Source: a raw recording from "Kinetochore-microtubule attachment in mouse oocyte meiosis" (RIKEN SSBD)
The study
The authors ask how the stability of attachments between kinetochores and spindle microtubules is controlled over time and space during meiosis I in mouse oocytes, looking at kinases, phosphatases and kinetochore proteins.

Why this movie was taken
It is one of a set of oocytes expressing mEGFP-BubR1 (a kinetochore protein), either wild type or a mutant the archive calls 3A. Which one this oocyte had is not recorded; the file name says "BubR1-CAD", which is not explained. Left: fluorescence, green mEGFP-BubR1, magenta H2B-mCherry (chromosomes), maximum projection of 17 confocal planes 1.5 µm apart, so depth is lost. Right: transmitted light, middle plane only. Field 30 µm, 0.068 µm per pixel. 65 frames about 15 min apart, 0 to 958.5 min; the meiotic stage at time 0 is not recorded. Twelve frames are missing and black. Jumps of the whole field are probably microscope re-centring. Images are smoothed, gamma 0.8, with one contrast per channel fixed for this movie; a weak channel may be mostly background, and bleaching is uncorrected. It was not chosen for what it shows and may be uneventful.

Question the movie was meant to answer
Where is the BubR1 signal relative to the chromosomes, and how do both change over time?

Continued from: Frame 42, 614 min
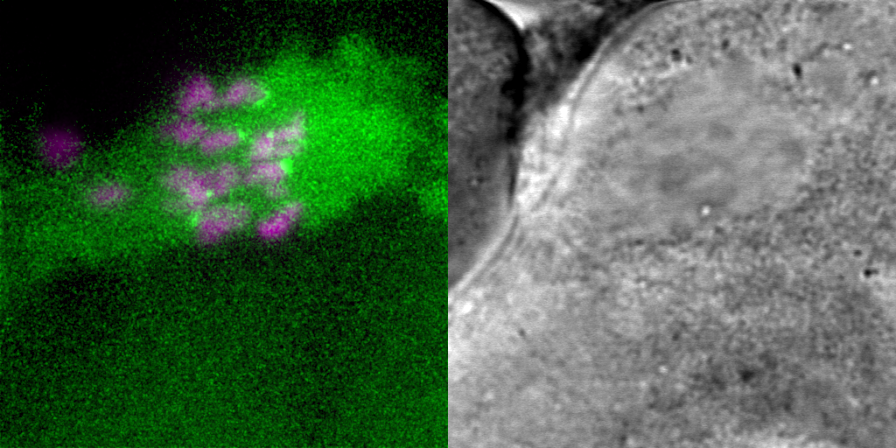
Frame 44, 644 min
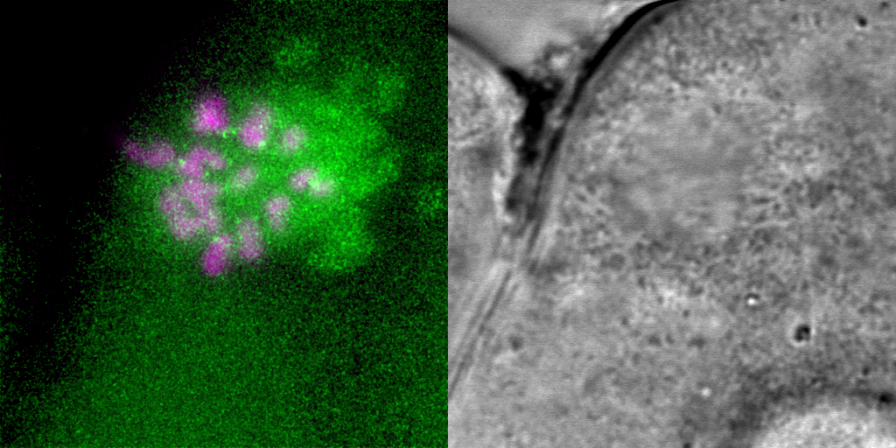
The oocyte is still in early prometaphase of what is probably meiosis II, with its chromosomes spreading rather than forming a plate. By 629 min the H2B-mCherry set widens from about 9 by 11 µm to roughly 14 by 13 µm, then holds that extent. The compact bodies, mostly about 2 µm, lie at varied positions around chromosome-poor gaps, with no shared axis. Microtubules pushing chromosomes over a new spindle could explain this. One small, dim body still stands alone near the cortex at 629 min; by 644 min none does, so it has probably joined the set, whose nearest bodies now reach the cortex.

Several kinetochores carry small BubR1 spots at chromosome edges, a little clearer at 644 min, which supports renewed loading without stable attachment. Diffuse BubR1 now surrounds more of the set but dims and breaks into rounded lobes, perhaps organelles around the spindle.

The adjoining cell still carries dim reporter at 629 min but none at 644 min, although transmitted light still shows it. A first polar body that is leaking or degenerating could do this, or its contents may have left the imaged planes. The division does not rest on this cell, because the oocyte's chromosomes hold only about half the H2B-mCherry present before anaphase.

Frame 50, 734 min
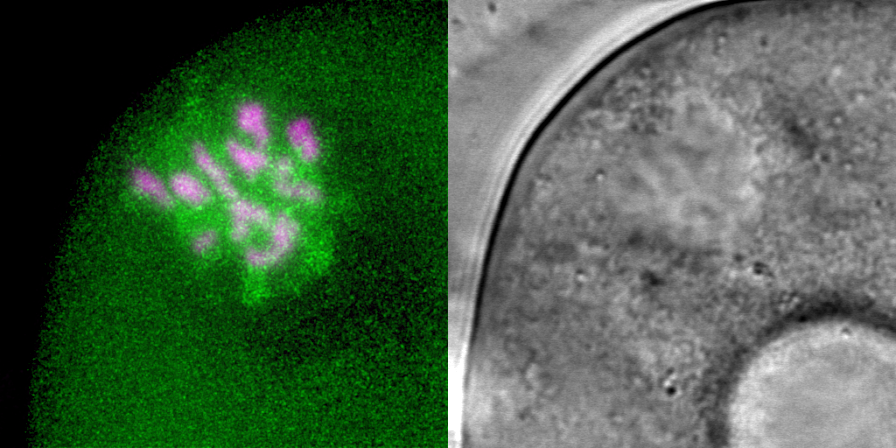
The chromosomes are probably orienting along a shared spindle axis, after microtubules pull the scattered set together. At 659 min the H2B-mCherry bodies are still spread, and one lies alone on the inner flank; at 674 min none is clearly isolated there, so it has probably rejoined the group. By 719 min the set is tighter, at about 11 µm. At 734 min several bodies are slim, roughly parallel rods about 3 µm long, staggered rather than in a plate. Stretching at bi-oriented kinetochores could explain this. The rods are as long as earlier bivalents, but a rod standing clear at 749 min holds only about 60% of the H2B-mCherry of an isolated bivalent. The whole set likewise keeps 55 to 60% of the amount before anaphase. Both fit two-chromatid chromosomes in meiosis II better than intact bivalents.

Kinetochores show hardly any distinct BubR1 spots at 734 min. The bright diffuse BubR1 on the inner flank shrinks by 674 min and is mostly gone by 719, leaving reporter between the chromosomes and in nearby clumps. Cytoplasmic reporter does not dim in parallel, so bleaching alone is unlikely. The adjoining cell shifts along the cortex, so oocyte rotation may also contribute.

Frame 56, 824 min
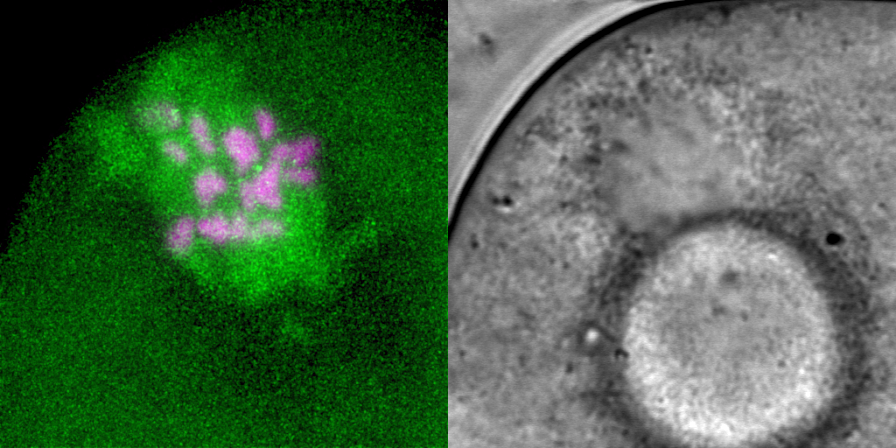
The chromosomes are probably still in prometaphase II: the loose alignment at 734 min does not tighten into a plate. By 824 min the main H2B-mCherry group remains about 10 µm across, with bodies scattered around the middle of the spindle region. Several slim rods have become rounder, through eased tension or tilting.

One chromosome fails to congress. It lies about 2.5 µm from its neighbour at 734 min and over 4 µm away at 764 min. At 809 min a probable match reaches the cortex, but by 824 min only a fainter body lies on that flank, nearer the group. It may have been drawn poleward by a faulty attachment, then returned, but its identity is uncertain.

Diffuse BubR1 returns strongly on the cortical and inner flanks, mostly after 764 min, suggesting a spindle pointing roughly toward the cortex; its loss by 719 min was therefore temporary. Only one or two kinetochores show a bright BubR1 spot at 824 min, so loading is sparse although the chromosomes are not aligned. The oil droplet approaches the spindle region, probably as cytoplasm moves or the oocyte turns.

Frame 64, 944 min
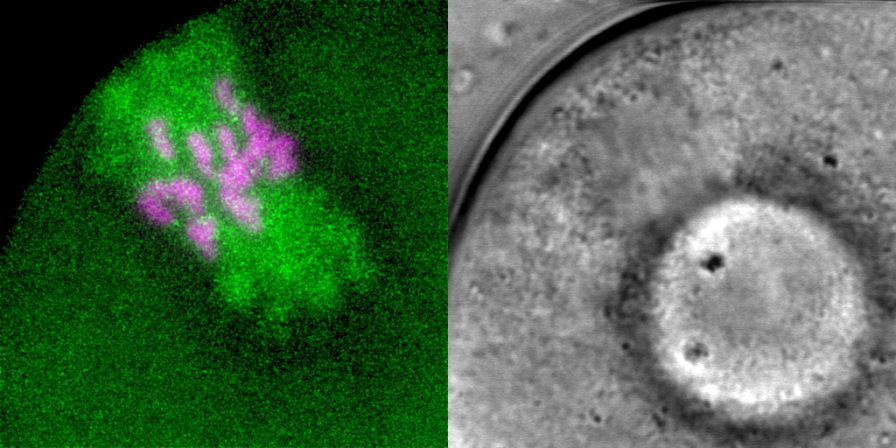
The chromosomes are probably bi-orienting again, now on a clearly bipolar spindle with one pole toward the cortex. At 869 min two bodies stand apart on the cortical side, one reaching far toward that pole, and the H2B-mCherry set spans about 16 µm along the spindle axis. By 884 min neither is isolated, so they have probably moved back, and more chromosomes become slim, nearly parallel rods about 3 µm long. The set tightens to roughly 11 µm by 944 min, but the rods stay staggered, so congression remains incomplete.

Kinetochores show almost no distinct BubR1: single bright spots come and go, with no lasting gain or loss, though the bright surroundings could hide weak ones. Diffuse BubR1 settles into two broad polar zones, and the inner one grows.

This perpendicular spindle is unusual for meiosis II, because arrested mouse oocytes keep the metaphase II spindle close and parallel to the cortex [PMC8448345]. It does not argue for an undivided meiosis I, since this set still holds only about 60% of the H2B-mCherry present before anaphase. A second spindle that has not yet aligned its chromosomes, or has not settled against the cortex, is more likely.

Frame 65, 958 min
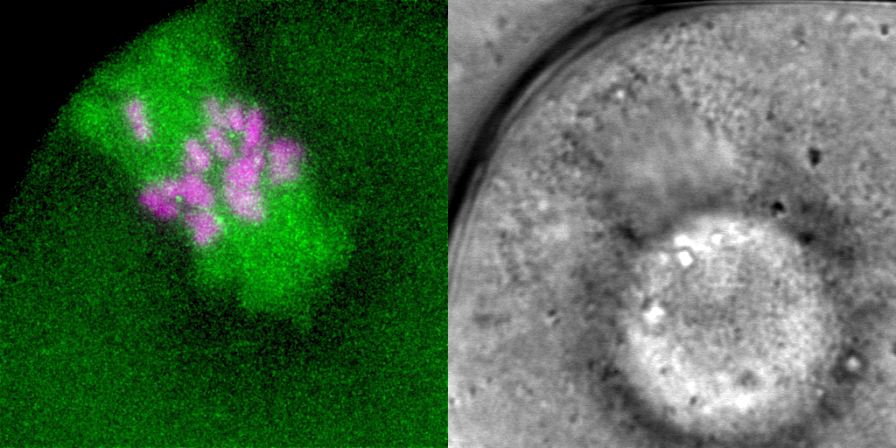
The chromosomes are still unstably positioned as the recording ends, and at least one is probably being pulled out of the group. A slim rod on the cortical side, the likely match of one at 944 min, goes from roughly 3 to 4.5 µm from its nearest neighbour and lies deep in the polar zone of diffuse BubR1. The rest of the set holds its place, so this is movement toward the cortical pole rather than oocyte drift; an uncorrected attachment favouring that pole could cause it. Several rods that were slim and parallel are now shorter or rounder, through lost tension or tilting, so the bi-orientation at 944 min was incomplete or not maintained.

A few kinetochores carry small BubR1 spots at chromosome edges, the brightest about twice as strong as any grain in the polar zones, as expected where attachment is weak. Both polar zones persist around an uncongressed set, and no anaphase is visible. The oocyte therefore most probably ends in prometaphase II, about eight hours after its homologues separated, still without a plate.

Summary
Cdk1-driven entry into meiosis lets a mouse oocyte condense its bivalents. Spindle microtubules then attach to kinetochores, and wrong attachments are released and remade. BubR1 normally gathers on weakly attached kinetochores and can help stabilise attachment. This oocyte broke down its germinal vesicle between 15 and 30 min. BubR1 spots appeared from 45 min, as bivalents spread over a probable microtubule ball, and were brightest around 165–195 min. The bivalents formed a belt by 180 min and partly stretched along a shared axis by 225 and 329 min, but no tight plate was seen. Kinetochore BubR1 declined from about 255 min, rebounded briefly at 434 min, and was nearly gone by 464 min. By then anaphase I had begun: about 20 bodies had become at least 28, each with roughly half a bivalent's H2B-mCherry, in two groups spanning about 20 µm. The retained set compacted around 509–569 min and then spread again with a few BubR1 spots (614–659 min). It kept only about 55–60% of the earlier H2B-mCherry, so the oocyte very probably entered meiosis II. It ended uncongressed, on a bipolar spindle pointing toward the cortex.

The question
The movie answers the question partly. Position is clear early on: BubR1 forms no chromatin spots at 0 min, then marks kinetochores at chromosome edges, often facing inward (75–195 min; clear at 165). The spots weaken with fluctuation as bivalents bi-orient (255–434 min), are nearly absent at 464 min and absent at 479–554 min, and return sparsely at 614–659 min. Later only single or few spots appear (824, 958 min). Diffuse BubR1 persists around the chromosomes and ends in two polar zones (944–958 min). The link to attachment is only inferred, because microtubules are unlabelled and bright surroundings can hide weak spots. Cytokinesis was not seen directly, and projection, blur and missing frames prevent counting chromosomes exactly. With one oocyte of unknown version, wild type and 3A cannot be compared.

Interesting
1. Kinetochores lose most visible BubR1 before any plate forms (255–404 min), then lose the rest as homologues separate (434–464 min). Attachments may satisfy the checkpoint without alignment, or the mutant may load poorly. I am fairly sure of the loss, not its cause. Test: quantify BubR1 and Mad2 per kinetochore in 3D, with cold-stable microtubules, in both versions.

2. Homologues separate from an unaligned arrangement, and the retained chromosomes then fail to form a plate for about eight hours, with strays moving toward the cortical pole (764–958 min). Separation is well supported by the halved H2B-mCherry; chromosome number and the cause of poor alignment are unknown. Reporter overexpression, the mutant or culture could each contribute. Test: image the whole oocyte with membrane, tubulin and centromere markers, then count chromosomes in both versions.

3. Diffuse BubR1 concentrates around the spindle and outlasts kinetochore spots. It may be a soluble pool, or simply reflect organelle exclusion or overexpression. Enrichment is fairly sure, function unknown. Test: compare free mEGFP and endogenously tagged BubR1, with FRAP and nocodazole.

